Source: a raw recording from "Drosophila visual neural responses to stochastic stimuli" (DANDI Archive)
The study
The authors alter ion channel expression in single cell types of the fly motion-detection circuit and ask how the timing of excitatory and inhibitory inputs bears on speed tuning. T4 cells respond to moving light edges, T5 to dark edges.

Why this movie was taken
It is one of many recordings collected to compare manipulated flies with controls. By its label, this female carries the slo (slowpoke potassium channel) overexpression transgene with no target cell type, so it is a genetic control. T4 and T5 in the optic lobe of the living fly express GCaMP6f, brighter when calcium rises; two-photon, 930 nm excitation. Left: fluorescence, fixed contrast. Right: dF/F against each pixel's 25th percentile in this clip, black -32.4% to white +424.7%, dim pixels damped. The session included isolated bars, but what was shown when in this clip is not stored. Clip 0 to 59.69 s, 195 frames, each averaging 4 raw frames (about 0.31 s, assuming the stated 13 Hz; the series header says 3 Hz), the first 780 of 12762 raw frames. No scale; orientation unknown. Stored frames appear already motion-corrected, so black margins and jumps may occur; bleaching is uncorrected. Horizontal stripes or uniform flicker are probably stray stimulus light. It may be uneventful.

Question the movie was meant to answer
Does the calcium signal of T4 and T5 neurons change during visual stimulation in this control fly, and if so where and when?

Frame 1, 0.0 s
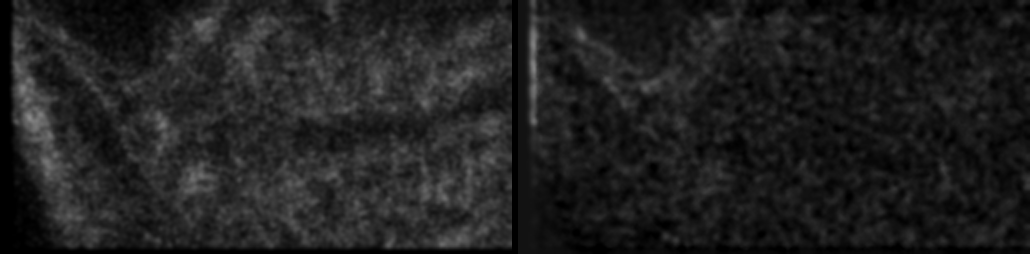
T4 and T5 neurons compute the direction of local motion in the fly's optic lobe. From other work, T4 dendrites lie in medulla layer 10 and T5 dendrites in lobula layer 1. Each cell compares excitatory and inhibitory inputs from neighbouring points in visual space, and the relative timing of those inputs helps set its preferred direction and speed. Their axons end in four lobula plate layers, one per cardinal direction, so a moving bar should raise calcium in only some layers, and only where its retinotopic position is crossed. Overexpressed Slowpoke, a calcium- and voltage-gated potassium channel, could shift that timing in a targeted cell type; here nothing is targeted, so the circuit should behave normally.

GCaMP6f labels a broad, grainy neuropil split lengthwise by a dimmer lane, probably densely packed T4/T5 processes, perhaps the layered lobula plate. A separate curved band beyond a dark gap may be a dendritic layer, but without orientation I cannot assign it. The neurons appear near their resting calcium level: dF/F is low and speckled across the neuropil, with no layer or patch standing out. The faint V-shaped rise follows tissue borders, so a slight residual shift explains it better than activity.

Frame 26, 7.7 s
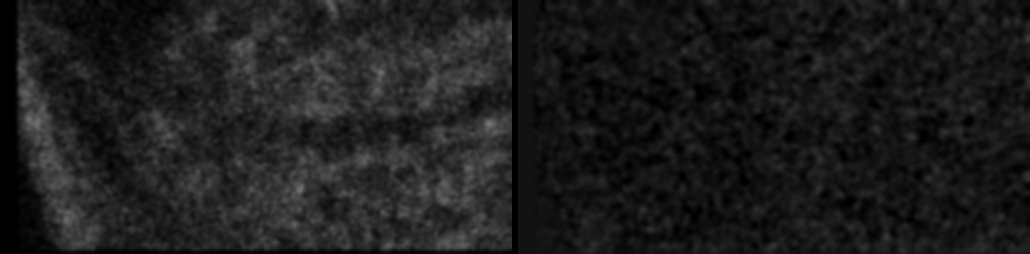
T4 and T5 stay near resting calcium for nearly all of these 7.7 s, with no sustained GCaMP6f rise in any layer or large patch of the neuropil. The V-shaped signal is gone by 1.2 s while the tissue borders remain, which supports the earlier reading of a small tissue shift rather than activity. One tiny spot at the neuropil's far edge, opposite the curved band, is the exception: it rises at 4.6 s, peaks at 4.9 s at about 160% dF/F, well above the speckle, and has faded by 6.5 s. Its smooth rise and fall fit a brief calcium transient in one or a few processes, but so close to the border this stays uncertain.

Such quiet fits what is known of these cells: motion in the wrong direction is suppressed on their dendrites, so only motion in the preferred direction drives them strongly (PMC7069908). Probably no effective stimulus reached most of these cells' receptive fields, but without the stimulus record, weak responses hidden in the speckle cannot be excluded.

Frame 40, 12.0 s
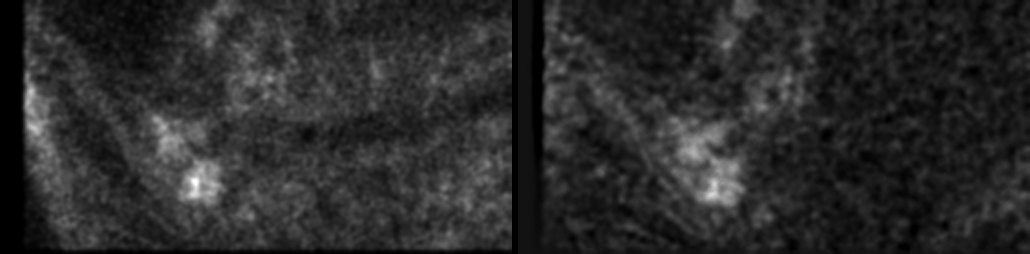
T4 and T5 cells now respond, in two separate places and at different times. At 8.9 s, calcium rises in clusters at the end of the neuropil away from the curved band, on both sides of the dim lane. The cluster on one side has largely faded by 9.8 s, while the other lasts longer and is weak by 10.5 s. After a near-quiet gap, processes at the opposite end, beside the dark gap, brighten sharply by 12.0 s, with weaker patches across the lane. The GCaMP6f signal rises in raw fluorescence too, so these patches are not just shift, though tissue movement explains the fainter streaks along the dark gap.

The unlabelled background also climbs steadily from about 8.6 s to 12 s, probably stray light from a screen that is filling with brightness. A light edge sweeping the visual field would do this, and T4 cells are the ones tuned to light edges (PMC7069908), so T4 is the likelier source of these responses. Neighbouring columns view neighbouring points in space, so the patchiness fits one edge reaching separate receptive fields at different times. The middle stays mostly quiet, perhaps because its cells prefer another direction.

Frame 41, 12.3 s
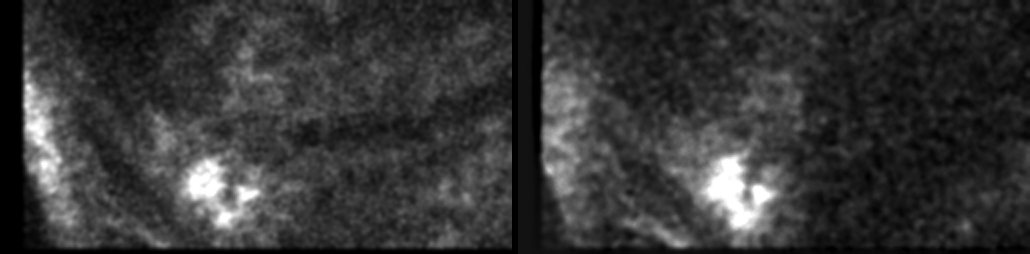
T4 and T5 processes beside the dark gap now fire their strongest calcium response so far. Within one 0.31 s step, GCaMP6f in this cluster climbs to the top of the dF/F scale, over fivefold its baseline, and the raw signal brightens with it. The active area also moves: the patch nearer the dim lane, lit at 12.0 s, fades while neighbouring processes farther from the lane light up, including a separate small spot. The patches across the lane become more diffuse and move along the neuropil with it. This hand-over fits an edge passing from one set of columns to the next, depolarising each enough to open calcium channels, though different layers or response delays could also produce it.

The curved band doubles its raw signal along a long stretch, while the tissue only settles back by a small fraction of the band's width, so calcium probably rises there as well. If it is a dendritic layer, its cells may be receiving the same stimulus. The unlabelled background is still brightening, which fits a light edge and therefore T4. The rest of the neuropil stays near rest, so the response remains local.

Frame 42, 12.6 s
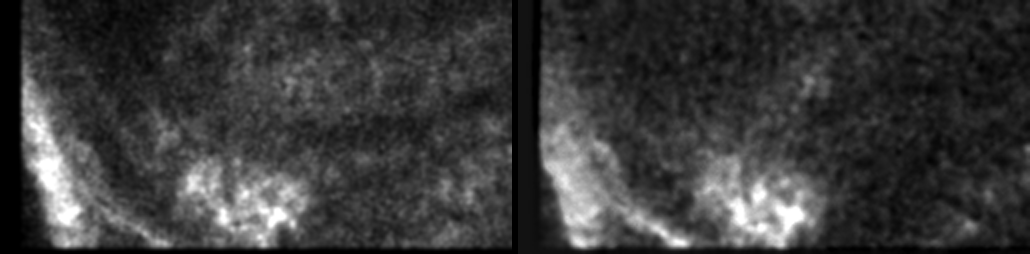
The calcium response in T4 and T5 processes spreads along the neuropil, away from the dark gap, while the first cells to respond begin to recover. The large group nearest the gap loses about a quarter of its mean signal within 0.31 s, from roughly 330% to 260% dF/F, with a few processes still near the top of the scale, while processes farther along, on the same side of the dim lane, rise strongly. The tissue shifts far less than the active area advances, so movement does not explain this hand-over. It fits an edge reaching new retinotopic columns: excitation ends in the first cells, their calcium channels close and calcium is cleared, while their neighbours depolarise. Different response delays remain possible.

In the curved band, the strongest signal also moves along its length, toward the end nearest the active cluster, which strengthens the case for real calcium activity there. A thin strand beside it brightens too, perhaps a neurite bundle, though slight movement at this border could contribute.

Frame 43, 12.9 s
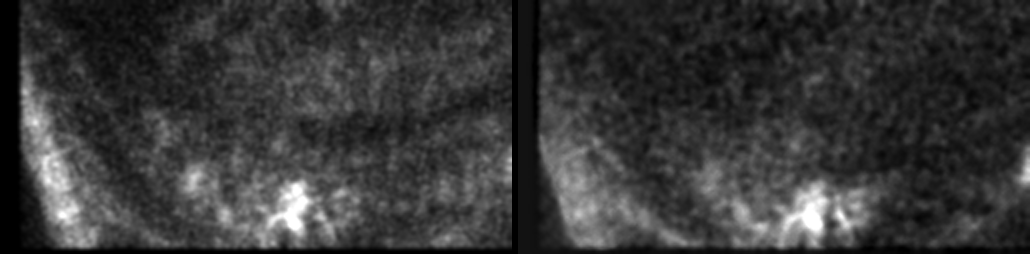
The calcium response keeps travelling along the neuropil, away from the dark gap, and its strongest part now occupies a smaller set of T4 and T5 processes. The broad group active at 12.6 s loses about a third of its signal but stays well above rest, while processes farther along reach the top of the dF/F scale and thin branches beyond them begin to light up. This third step, with the same heading and on the same side of the dim lane, strengthens the case for an edge crossing successive columns, probably within one layer, over different layers taking turns. GCaMP6f itself takes a few hundred milliseconds to decay, so calcium entry in each process is probably briefer than its glow.

The curved band and its strand dim together, with the band's signal now strongest near the end it was moving toward. That order fits excitation passing along the band and then ending. A separate patch brightens at the neuropil's far edge, in raw signal too: possibly another receptive field being reached, but the border position leaves this uncertain.

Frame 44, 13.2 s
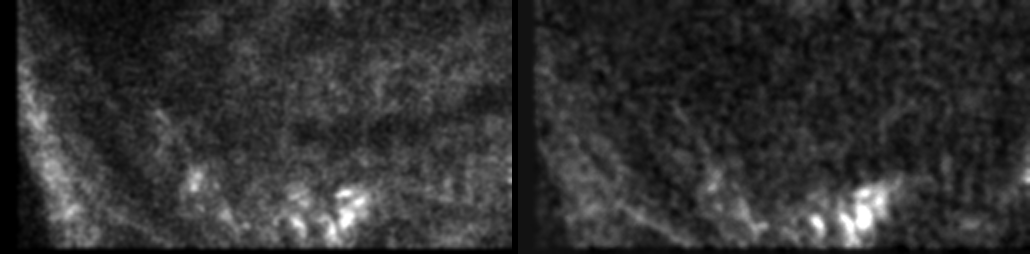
The wave of calcium takes a fourth step in the same direction: the thin T4 and T5 branches that were only beginning to light up now reach the top of the dF/F scale, together with a new group of processes just beyond them. Behind them, the 12.9 s cluster falls by about 40%, leaving separate bright cores, probably the cells with the strongest calcium load still clearing it. The tissue shifts by only a few percent of this advance, so movement cannot produce it. The activity stays on one side of the dim lane, well away from the lane itself, which fits an edge exciting successive columns of one direction-selective layer. The layer's identity remains unknown, and the brightened background still favours T4 over T5.

The curved band dims further in raw signal as well, consistent with its cells recovering. The streaks along the dark gap are less certain, given the slight movement. The patch at the far edge weakens, and most of the neuropil across the lane stays near rest.

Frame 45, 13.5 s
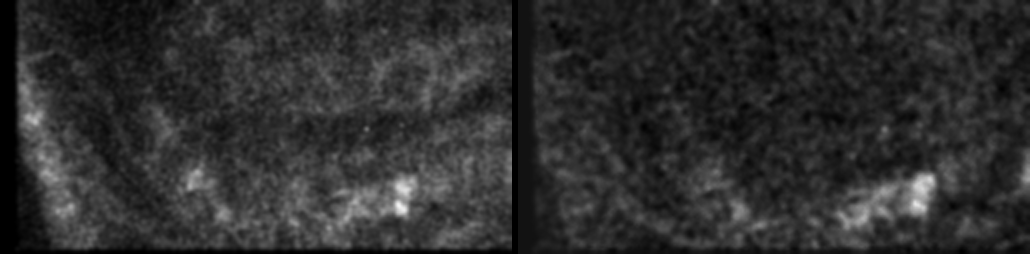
The wave takes a fifth step along the neuropil, but its leading group of T4 and T5 processes responds less strongly than the previous one. Processes just ahead of the 13.2 s cluster, near rest one step ago, now carry the highest calcium, yet stay below the top of the dF/F scale. A stationary bright spot nearer the dark gap shows that the tissue has not shifted with the wave.

Behind the front, the cells lit at 13.2 s drop to a moderate, graded glow, and the small bright core farther back has nearly gone. This trail fits excitation ending while calcium is cleared and GCaMP6f releases it. The weaker peak may mean less drive, fewer responding processes in this plane, or an edge that had only just arrived when the frame was averaged.

The curved band fades a little further, consistent with recovery. Across the dim lane the neuropil remains near rest, so the response still appears confined to one strip, probably one direction-selective layer.

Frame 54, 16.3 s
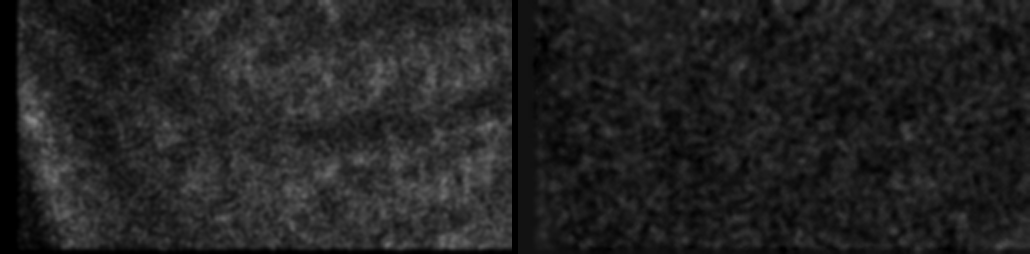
The T4 and T5 neurons return to resting calcium, and the wave ends without a visible sixth step. By 14.2 s most of the active strip has fallen close to baseline. Only a small core remains at the 13.5 s leading position, and it fades through 14.8 s and is gone by 15.4 s. Losing most of the signal within about 0.6 s fits excitation ending, calcium being pumped out and GCaMP6f releasing what it holds. The core was among the last to be excited and the brightest, so it would naturally clear last.

A weak patch nearer the dark gap also lingers until about 14.8 s, though the wave left that end earlier; those processes may have responded later or cleared calcium more slowly. The curved band dims too, but slight movement there, seen as a thin streak along its border, makes its time course less certain.

From 15.4 s no group stands out, so the cells do not fire on after the response. The edge probably left the imaged receptive fields or stopped.

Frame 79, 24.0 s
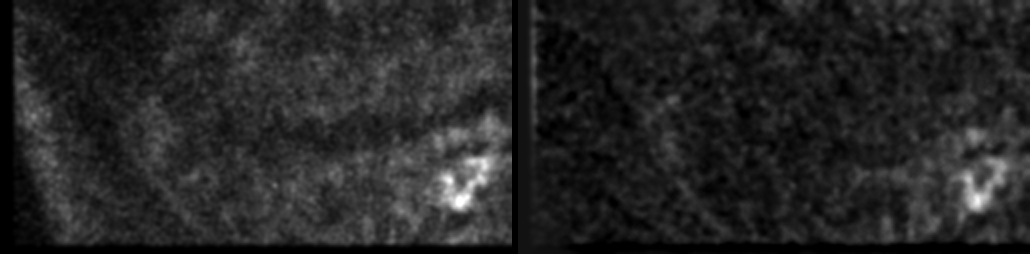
T4 and T5 processes stay at resting calcium until about 20.3 s, then another strong response builds at the end of the neuropil away from the curved band. A faint, scattered GCaMP6f rise at 21.5 s becomes, by 22.2 s, an intense core with weaker neighbours, mostly on one side of the dim lane, with a short-lived patch across it near 22.5 s. By 24.0 s the surrounding processes have dimmed, but the core stays bright in the same place, joined to a looped branch.

Unlike the earlier wave, this activity narrows rather than travels. GCaMP6f decay alone would hardly keep the core so bright for 1.8 s, so calcium probably kept entering, under a slow or lingering edge, or a second stimulus reached the same receptive fields. The unlabelled background, high since the first wave, starts to fall near 22 s. If this is stray screen light, the screen is darkening, probably behind a dark edge, which would drive T5 rather than T4.

A faint patch beside the dark gap appears in raw signal at 24.0 s and may be a new onset, although the border there has shifted.

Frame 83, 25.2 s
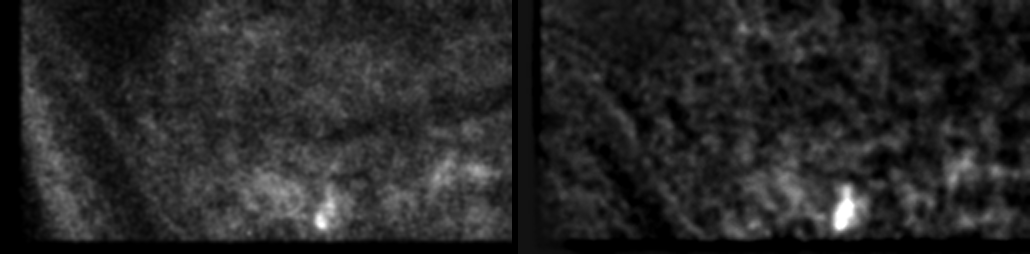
T4 and T5 processes now carry a second travelling calcium wave, with the same heading and on the same side of the dim lane as the 12.0–13.5 s wave. GCaMP6f first rises weakly beside the dark gap at 24.3 s, then in a stronger cluster farther along at 24.6 s, and farther still at 24.9 s. By 25.2 s that cluster is fading, while a compact spot ahead of it jumps to the top of the dF/F scale, probably a few strongly driven terminals. The wave keeps the same distance from the lane as the first one, which supports an edge again crossing successive columns of one direction-selective layer.

This time the background is darkening, where it brightened during the first wave. The same layer therefore probably answers first a light edge through T4 and now a dark edge through T5, as known from other work, where both cell types send axons to each layer (PMC7069908).

The far core stays bright until 24.6 s, then drops sharply by 24.9 s, as expected when calcium entry stops, though a small focus change could help. It was active before the wave began, so the wave did not cause it. Streaks along the gap at 25.2 s follow shifted borders.

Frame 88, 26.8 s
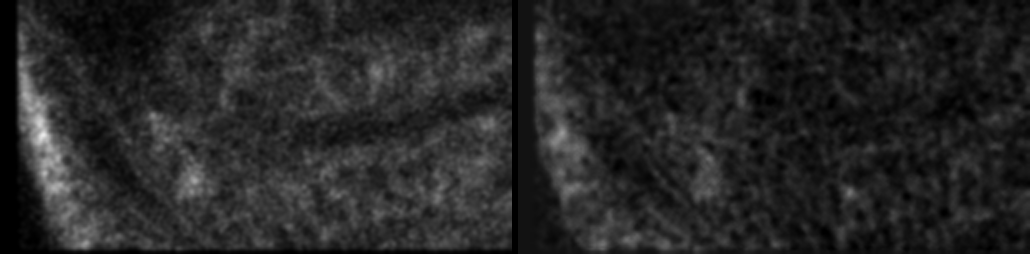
The second wave moves on and ends, and T4 and T5 processes along the strip return close to rest by 26.8 s. The compact spot stays at the top of the dF/F scale until 25.5 s. By 25.8 s it has dimmed, and an oblique row of processes ahead of it lights up, still on the same side of the dim lane. The row's far end stays brightest at 26.2 s, and little remains by 26.5 s. This order extends the earlier heading and supports an edge leaving successive columns, with calcium entry stopping and GCaMP6f decaying within about 0.6 s. The background has by now fallen to its low level, as if the dark edge had finished its sweep.

As the wave fades, the curved band brightens from 25.5 s and stays bright, while a weak patch appears beside the dark gap. Unlike at 12.3–12.9 s, the band's signal does not pass along its length, and it rises with the largest tissue movement so far. A change of focus or position therefore explains it better than new input, though some calcium activity is possible.

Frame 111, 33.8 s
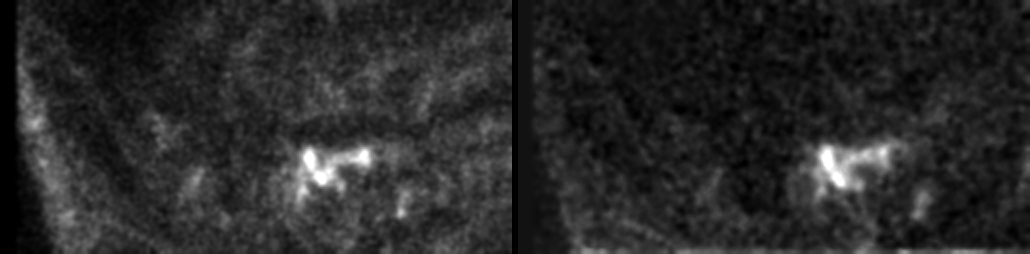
T4 and T5 processes start a third travelling wave, this time toward the dark gap, after resting until 32.6 s. Calcium first rises at 32.9 s at the far end, across the dim lane from the earlier waves. At 33.2 s a long strip there is strongly active, with weaker processes on the near side. By 33.5 s activity crosses to the near side and moves toward the gap, and at 33.8 s a forked cluster bordering the lane reaches the top of the dF/F scale while the far strip has returned to rest. The raw GCaMP6f signal brightens too. These hand-overs fit an edge crossing the same columns in the opposite order. The active processes hug the lane, less than half as far from it as in the earlier waves, so a neighbouring layer with the opposite preferred direction is probably responding.

Before this, the curved band and the patch beside the gap stay raised for several seconds and subside together by 32.6 s without launching a wave, while the neuropil's far end is slightly dimmer than before. This joint, slow change fits a drift of focus better than new input, though sustained calcium in the compact patch remains possible.

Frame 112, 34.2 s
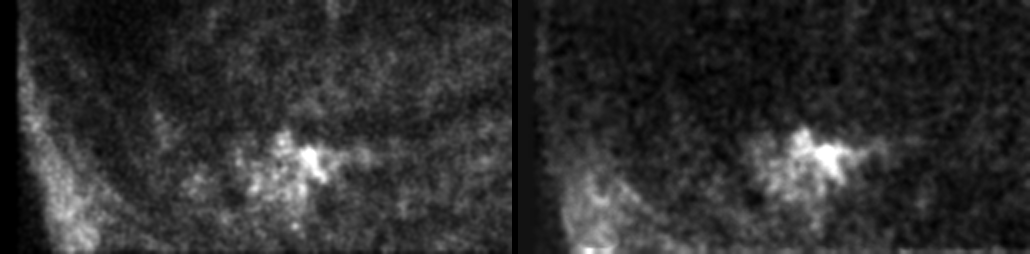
The calcium wave takes another step toward the dark gap, within 0.31 s, opposite to the two earlier waves. The arm of the fork pointing away from the gap and the patch beyond it fade, while T4 and T5 processes form a new lobe and a broad spray of fine branches on the gap side. The core stays at the top of the dF/F scale in the same place, so the tissue has not simply slid.

This probably means an edge moving the other way through the same columns. The activity still lies close to the dim lane, so this side of the neuropil probably holds two adjacent layers with opposite preferred directions, one beside the lane and one deeper. Layers tuned to opposite directions are known to lie next to each other in the lobula plate. Several ordered steps since 32.9 s make unequal delays an unlikely explanation. The background starts to brighten again, which fits a light edge and T4.

The curved band's end nearest the active strip brightens broadly, in raw GCaMP6f too, while the tissue shifts very little. This is consistent with activation of dendrites.

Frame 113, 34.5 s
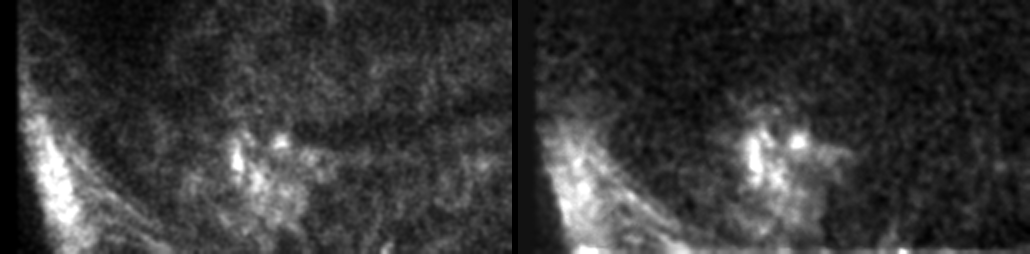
The calcium wave takes a further step toward the dark gap, which confirms a heading opposite to the two earlier waves. The T4 and T5 processes of the 34.2 s core drop from the top of the dF/F scale to a weak glow within 0.31 s. The lobe on their gap side peaks as a compact spot in nearly the same place, and an elongated process nearer the gap, dim one step ago, becomes just as bright. Because the old core fades where it was, tissue movement cannot explain this hand-over. A layer beside the dim lane with the opposite preferred direction remains the likeliest source, though individual cells are unresolved.

The curved band brightens strongly along a longer stretch, in raw GCaMP6f too, and its peak has moved along the band away from the end that lit up first. The order is the reverse of 12.3–12.9 s, just as the wave's heading is reversed. The tissue is nearly still, so calcium in the band is the better explanation. Because the background is brightening as it did then, the band may be T4 dendrites in medulla layer 10, answering a light edge. The strands that light up in the gap would then be T4 axons.

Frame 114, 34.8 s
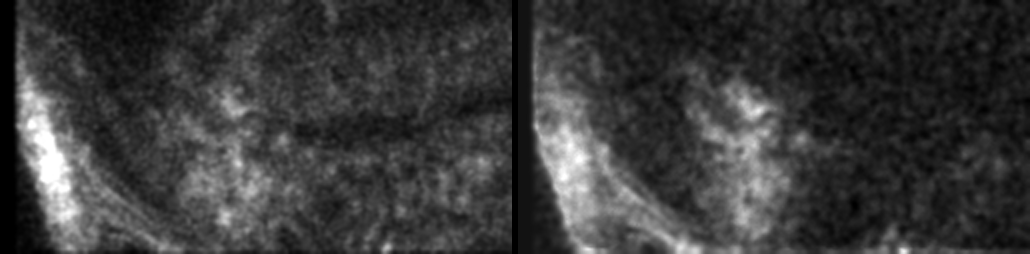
The T4 and T5 response changes from a few intensely active processes to a broad, moderate one across the neuropil's width, close to the dark gap. The compact spot falls from the top of the dF/F scale to a faint trace in the same place, and the elongated process nearer the gap also loses its peak, as expected when excitation ends and calcium is cleared. Patches appear beside and ahead of them, including a new one beyond the line of the dim lane. The active area moves farther toward the gap, a further step in that direction.

The sideways spread probably means that cells in more than one layer are now excited. The first wave also had a weaker partner across the lane when it was near the gap at 12.0–12.6 s, so this part of the neuropil may simply bring several layers together.

The curved band stays bright and its peak keeps moving along its length, away from the end nearest the active strip. The tissue is still, so this probably reports calcium in successive columns of the same layer.

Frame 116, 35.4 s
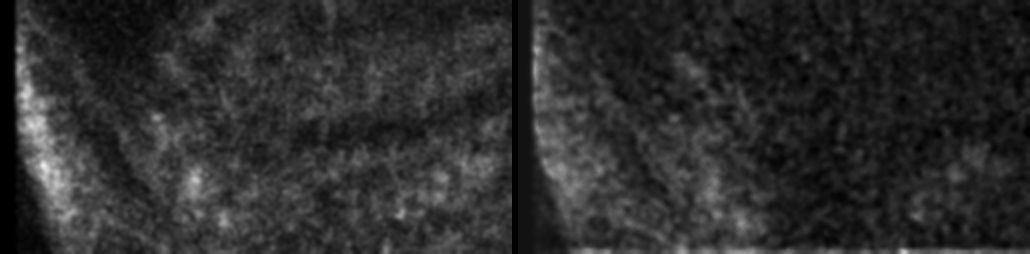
The response toward the dark gap ends, after one last step. By 35.1 s most T4 and T5 processes active at 34.8 s have dropped sharply, while a compact patch nearer the gap, at the neuropil's rim and only faint before, becomes the brightest spot. GCaMP6f there rises in the raw signal too, then falls to a weak trace by 35.4 s. This fits an edge exciting a last set of columns in the same order before leaving their receptive fields.

A diffuse glow on one side of the lane's line fades more slowly and lingers at 35.4 s, probably residual calcium and GCaMP6f decay in many weakly driven terminals.

The curved band loses about half its signal over the same 0.6 s, with its glow now centred toward the end farthest from where it began. The strands beside it fade with it. The tissue moves little, so its cells are probably recovering in the order in which they were excited.

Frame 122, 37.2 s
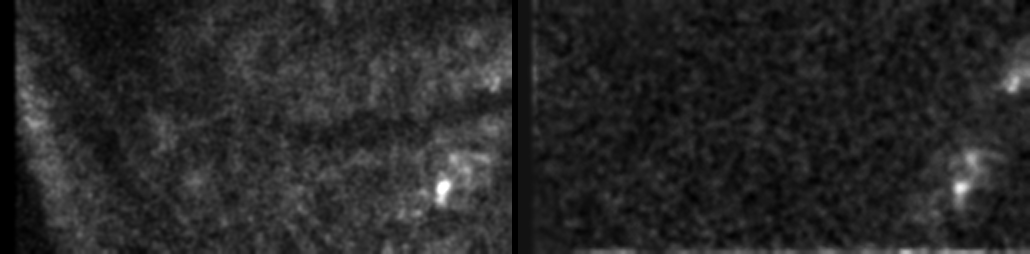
T4 and T5 processes first return to rest, then a new calcium response starts at the neuropil's end away from the curved band, on both sides of the dim lane. The diffuse glow near the dark gap and the curved band's signal sink together and are nearly gone by 36.6 s. This is slower than the roughly 0.6 s decay after earlier peaks, so some cells may still be weakly driven, or carry a larger calcium load to clear.

At 36.9 s two small spots rise on one side of the lane and a weaker one across it. By 37.2 s one becomes an intense core with a curved branch, while its neighbour nearer the gap dims. The spot across the lane brightens in place, so GCaMP6f reports calcium rather than shift.

The core lies close to the looped core of 24.0 s but not on it, so neighbouring terminals rather than the same ones are probably active. The background is still brightening, which again points to a light edge and T4. Near-simultaneous activity across the lane implies at least two groups of terminals, perhaps in different layers, share this stimulus.

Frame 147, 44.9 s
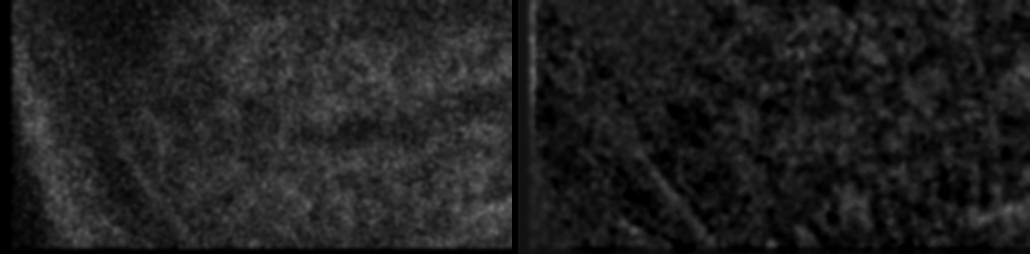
The response at the end away from the curved band dies out where it began, and T4 and T5 processes then rest for about six seconds. The core stays near the top of the dF/F scale from 37.5 to 38.2 s. By 38.5 s the core and its curved branch have dropped to a weak glow in the same place, while the patch across the dim lane has almost gone, and the neuropil is at baseline by 38.8 s. The second-long plateau suggests calcium kept entering until about 38.2 s. No neighbouring group lights up in turn, so only these receptive fields were excited in this plane.

The background stays high throughout this quiet period, so a bright but unchanging screen does not drive these cells, as expected of motion detectors. At 44.9 s a short, weak band at the far corner and a mottled pattern over the whole neuropil appear in dF/F. They coincide with a clear jump of the tissue, its lane looks blurred and streaks reappear along the dark gap, so movement or a focus change explains this moment's pattern.

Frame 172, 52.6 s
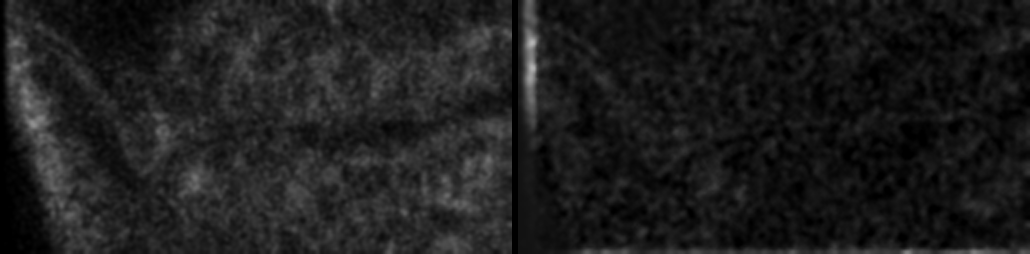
T4 and T5 processes carry a fourth travelling wave, toward the dark gap like the third. It begins at the far end at 45.2 s, mainly across the dim lane, spreads over both sides at 45.5 s, and becomes an elongated cluster bordering the lane in mid-neuropil at 45.8–46.2 s, at the top of the dF/F scale. It then advances toward the gap, weakening at 46.5 and 46.8 s, and ends as a faint patch on both sides of the lane's line by 47.4 s. GCaMP6f rises in the raw signal too, and each group fades as the next lights up, so an edge is probably crossing successive columns. The wave hugs the lane as the third did, which supports one layer there tuned to this heading.

Two things differ from the third wave: the unlabelled background falls, and the curved band stays near rest. A dark edge driving T5 would explain both, if the band holds T4 dendrites.

Near 49.2 s weak responses appear in mid-neuropil on both sides of the lane and fade within a second, while the background finishes falling. Later, only a faint far-end patch appears near 51 s. Spots beside the gap and in the curved band stay slightly raised together, probably from slow drift of position or focus.

